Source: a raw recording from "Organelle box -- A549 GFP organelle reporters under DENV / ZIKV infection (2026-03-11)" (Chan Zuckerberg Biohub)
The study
Live A549 human lung adenocarcinoma cells, each well carrying one GFP-tagged organelle marker, were imaged in 3D every 6 hours on a spinning-disk confocal, in two uninfected wells, one set with Dengue virus and one with Zika virus. The collection allows organelles to be compared across these conditions. For this marker there are 17 uninfected fields (wells A6, B6), 9 Dengue (C6) and 9 Zika (D6).

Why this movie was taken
It is one uninfected control field, well A6, not chosen for what it shows. Left panel: GFP-tagged GOLGA2, a Golgi apparatus marker, as a maximum projection that may not span the cells' whole depth, shown with gamma 0.7 and fixed contrast; the brightest parts can saturate. Right panel: label-free phase of the same field, one plane. Scale 0.353 µm per pixel. Only 4 frames, at 0, 6, 12 and 18 h after the first; cells can move, divide or detach unseen between them. Filming began a few hours after virus was added to the infected wells. Bleaching, drift and focus are uncorrected. Fields of one well may overlap and are not independent replicates.

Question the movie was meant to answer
What do the GOLGA2 signal and the cells look like over 18 h without virus, as a baseline for the infected wells?

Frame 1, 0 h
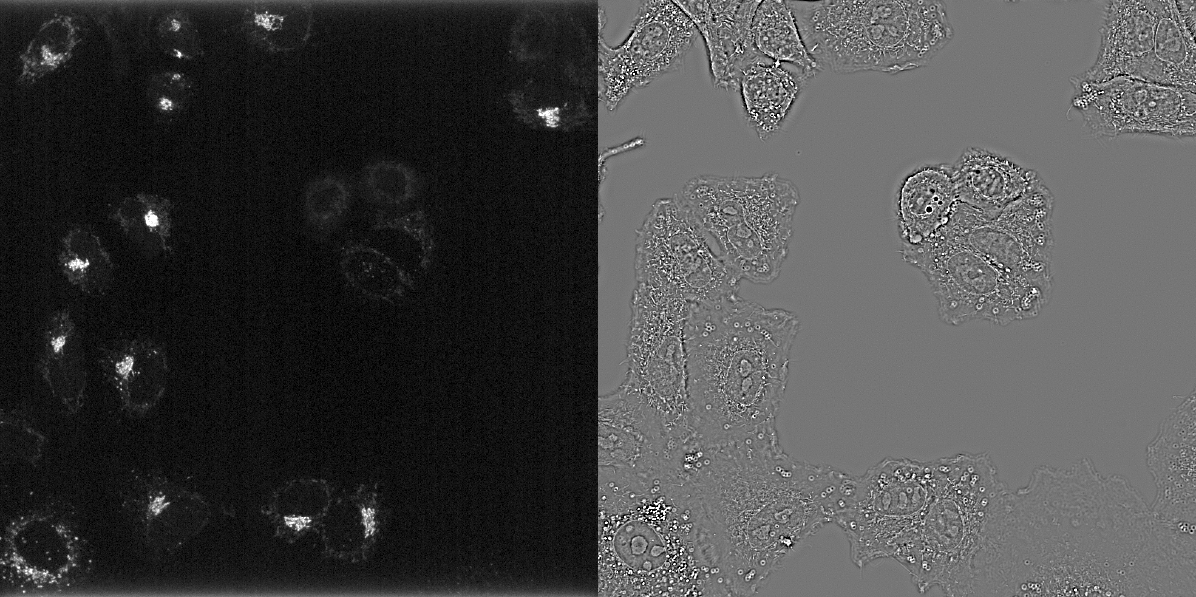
These A549 lung carcinoma cells carry GFP on GOLGA2 (GM130), a matrix protein on the cytoplasmic face of the cis-Golgi. In other cells it helps tether vesicles arriving from the ER and link stacks into a ribbon, which dynein and microtubules hold near the centrosome; the ribbon breaks up in mitosis and re-forms afterwards. Dengue and Zika virions mature through this secretory route, so this well shows how much Golgi shape varies without virus.

At the outset most labelled cells hold an intact, centralized Golgi: GOLGA2 gathers in one compact or ragged cluster against one side of the nucleus, with a few outlying puncta. The faint rim around many nuclei may be tagged protein outside the Golgi, or autofluorescence.

One division is probably just ending. Two small, tapered neighbours at the top touch at a narrow bright point, and each carries two GOLGA2 masses, the smaller one facing the contact. In other cells each daughter re-forms one Golgi element near the midbody and a larger one near the centrosome, which then merge (PMC5879097).

The population is already mixed. One granule-rich cell in the lower left corner carries GOLGA2 as puncta scattered around its interphase nucleus, so a dispersed Golgi occurs here without infection. The central four-cell island is no more than about a tenth as bright as the ribbons, from low expression or a Golgi outside the projected depth; its rounded member contains small dark inclusions.

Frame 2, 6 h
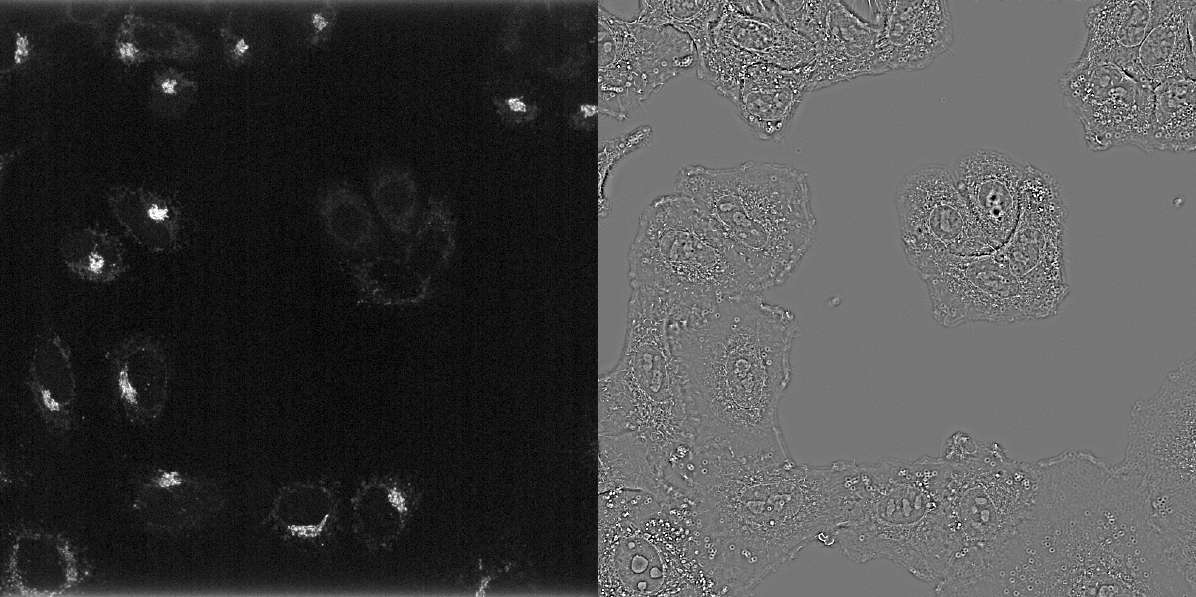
Golgi ribbons stay whole over these 6 h but shift around the nucleus. In one left-hand cell the GOLGA2 cluster passes from one nuclear pole to the opposite one, while its neighbour's ragged mass becomes a band along the nuclear edge. This probably reflects centrosome repositioning or nuclear rotation as cells migrate and spread.

At the top, the lower small daughter's two GOLGA2 masses have become one cluster with about the same total signal, as expected if the midbody-side element joined the centrosomal one.

The population is probably dividing. In the upper-right island, the elongated lower cell's position now holds two cells, each with a compact Golgi; their GOLGA2 signals together roughly equal the single Golgi seen before, which favours an unseen division over a cell arriving from outside. The broad cell at the top is also replaced by two cells whose Golgi signals sum to about its own, though neighbours moved here and the tracing is less sure.

The granule-rich cell keeps a dispersed Golgi, but it lies partly out of view, so its spread cannot be compared. The central island still has four cells and weak signal. The rounded cell is gone: two flat cells lie there, and dark inclusions now sit over the nucleus of the neighbour, so the rounded cell may have respread and changed places, or new inclusions formed.

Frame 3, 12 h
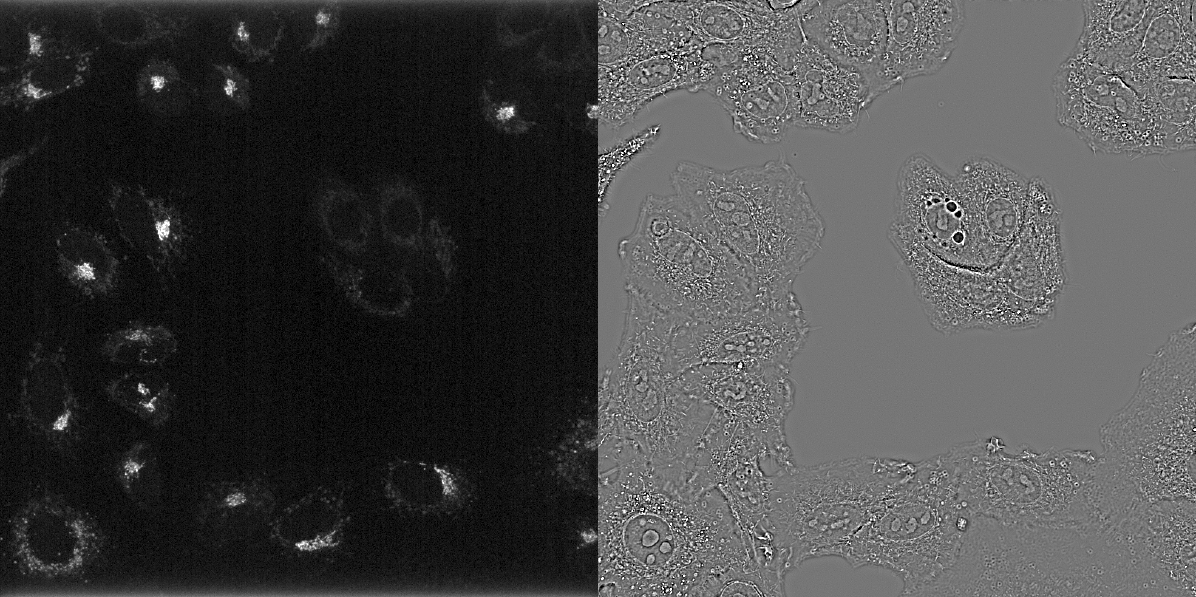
Two cells on the left have probably divided. Where one large cell with a single Golgi band stood, two interphase cells now lie side by side, with nuclei of about 170 and 190 µm² against roughly 285 µm² before. One carries a faint, loose GOLGA2 cluster plus an arc of puncta across its nucleus, the other two separate clumps over its nucleus. This would fit Golgi masses rejoining after mitosis, as seen in other cells, although mitosis itself fell between frames. Just below, two Golgi-bearing cells also replace one; each holds roughly half of the earlier Golgi signal, which again favours division over a neighbour moving in. These two already have one cluster each, so they may have divided earlier in the interval.

The granule-rich cell, now better in view, still surrounds its nucleus with GOLGA2 puncta, so its dispersal has lasted 12 h and is not a brief mitotic state. A broad cell entering at the right edge shows scattered puncta too, but most of its nucleus, and perhaps its main Golgi, is still outside the field.

The central island stays weakly labelled. Dark inclusions, perhaps lipid droplets or vacuoles, the largest now about 2.7 µm across, lie in its upper-left cell rather than its neighbour; these cells may have traded places again, or the inclusions arose anew.

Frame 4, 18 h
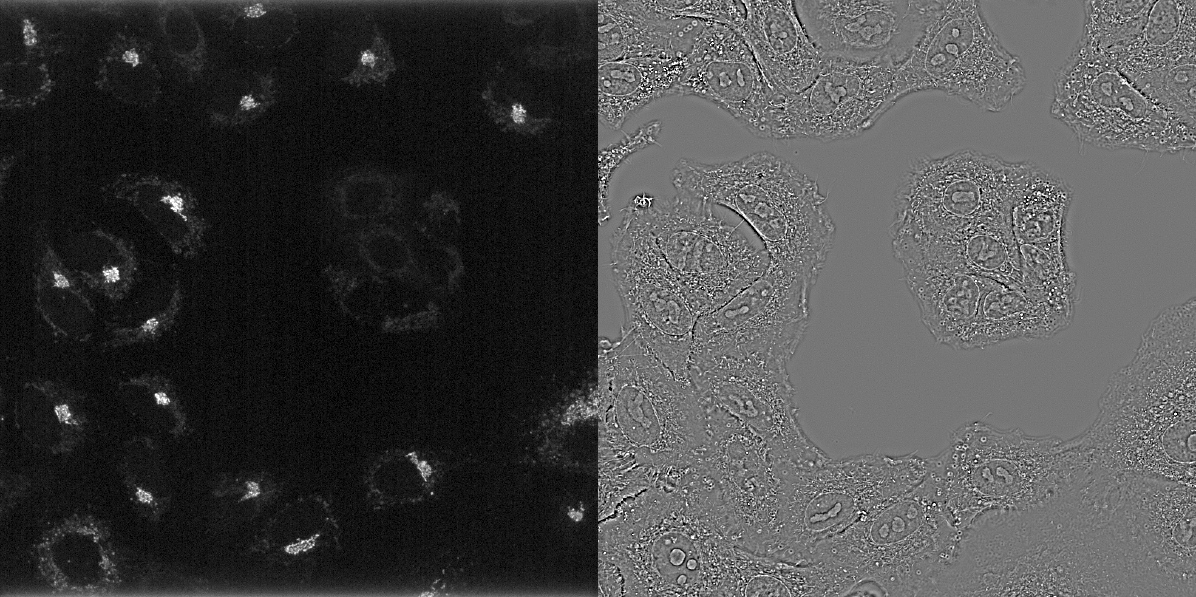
The population keeps proliferating, most clearly in the isolated central island, where six nuclei now sit where four cells did. Two round nuclei remain single, while a close pair now stands where each of the two flatter cells lay. Open space surrounds the island, so division is likelier than immigration, although no mitosis was caught. GOLGA2 signal stays weak in every member, as expected if low expression passed from parent to daughters; the paired cells show it as loose patches beside the nucleus and the other two only as a diffuse rim, so no compact ribbon is seen here. The dark inclusions are no longer seen, perhaps consumed, shared out or outside the phase plane.

On the left, one more Golgi-bearing cell is present than before. The nearest candidate parent keeps almost all its GOLGA2 signal and a nucleus of about 275 µm², so the extra cell more likely moved in than came from its division. Just below, the probable daughters from 12 h now most likely each carry one tight GOLGA2 cluster instead of loose puncta or separate clumps, supporting ribbon reassembly after mitosis.

The granule-rich cell still rings its nucleus with puncta. The broad right-edge cell, now further into view, has a bright but ragged, spread-out Golgi beside its nucleus. Stable dispersal in one uninfected cell therefore belongs to the baseline, and dispersal alone cannot indicate infection.

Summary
These A549 cells mostly keep their Golgi as one ribbon beside the nucleus, marked by GOLGA2. In other cells, dynein, microtubules and matrix proteins hold it near the centrosome, and it disassembles and re-forms around mitosis. At 0 h most labelled cells had one compact or ragged juxtanuclear cluster, and a pair of small cells with mirrored double masses was probably finishing cytokinesis; by 6 h one of them had a single cluster. Between 0 and 6 h some ribbons shifted around the nucleus, and one or two cells were replaced by pairs sharing about the same total Golgi signal. By 12 h two left-hand cells had probably divided as well; one pair carried loose or separate clumps, and by 18 h each of these probable daughters most likely held one tight cluster. The central island went from four cells to six nuclei between 12 and 18 h while its signal stayed weak. One granule-rich cell kept perinuclear puncta in all four frames. Most divisions are inferred from cell numbers, nuclear size and Golgi signal, because no mitosis was caught.

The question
The movie answers the question partly. Without virus, most cells keep a compact juxtanuclear GOLGA2 cluster at all four times, while the ribbon's shape and side of the nucleus vary. The cells stay attached, spread and apparently proliferating, with no widespread loss or rounding. The baseline also includes lasting dispersal in one cell (0–18 h), a spread-out Golgi in a cell entering at the right edge (12–18 h), loose clusters in probable daughters (12 h) and a weakly labelled island (0–18 h). Three other uninfected fields, from both wells, also contain dim cells and some scattered or ring-shaped Golgi, and two of them catch rounded dividing cells with scattered puncta. This matters because dengue and Zika expanded or dispersed GM130 in other cell lines (PMC8648732): dispersal or dimness alone cannot indicate infection here. Few fields, 6 h gaps and a possibly incomplete projection cannot give frequencies; scoring all uninfected fields is needed.

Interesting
1. The granule-rich cell rings its nucleus with GOLGA2 puncta for 18 h without visibly dividing. It may have lost centrosomal Golgi anchoring, or be stressed or senescent; senescent fibroblasts also show Golgi dispersal (PMC4661525). Granule autofluorescence is not excluded, although at 0 h the brightest puncta lay away from the densest granules. Persistence is fairly certain, the cause unknown. Staining for endogenous GM130, TGN46, pericentrin, microtubules and senescence markers, an untagged control, and a cargo-transport assay would test this.

2. Weak GOLGA2 signal persists in the central island as its cell number rises, suggesting heritable low expression in a clone. Two members show only a diffuse rim and the others loose patches, so they may not all express alike. Confidence is moderate, since a Golgi outside the projection could also look dim. Full-depth stacks, endogenous GM130 staining and regrowth of sorted dim cells would separate these.

3. Dark inclusions appear in island cells at 0, 6 and 12 h, reaching about 2.7 µm at 12 h, but not at 18 h. They may be lipid droplets consumed or shared between daughters, or vacuoles; confidence is low with one phase plane. Lipid dye, lysosomal dye and imaging every few minutes would show their identity and fate. This matters because dengue capsid protein accumulates on lipid droplets (PMC2760139).

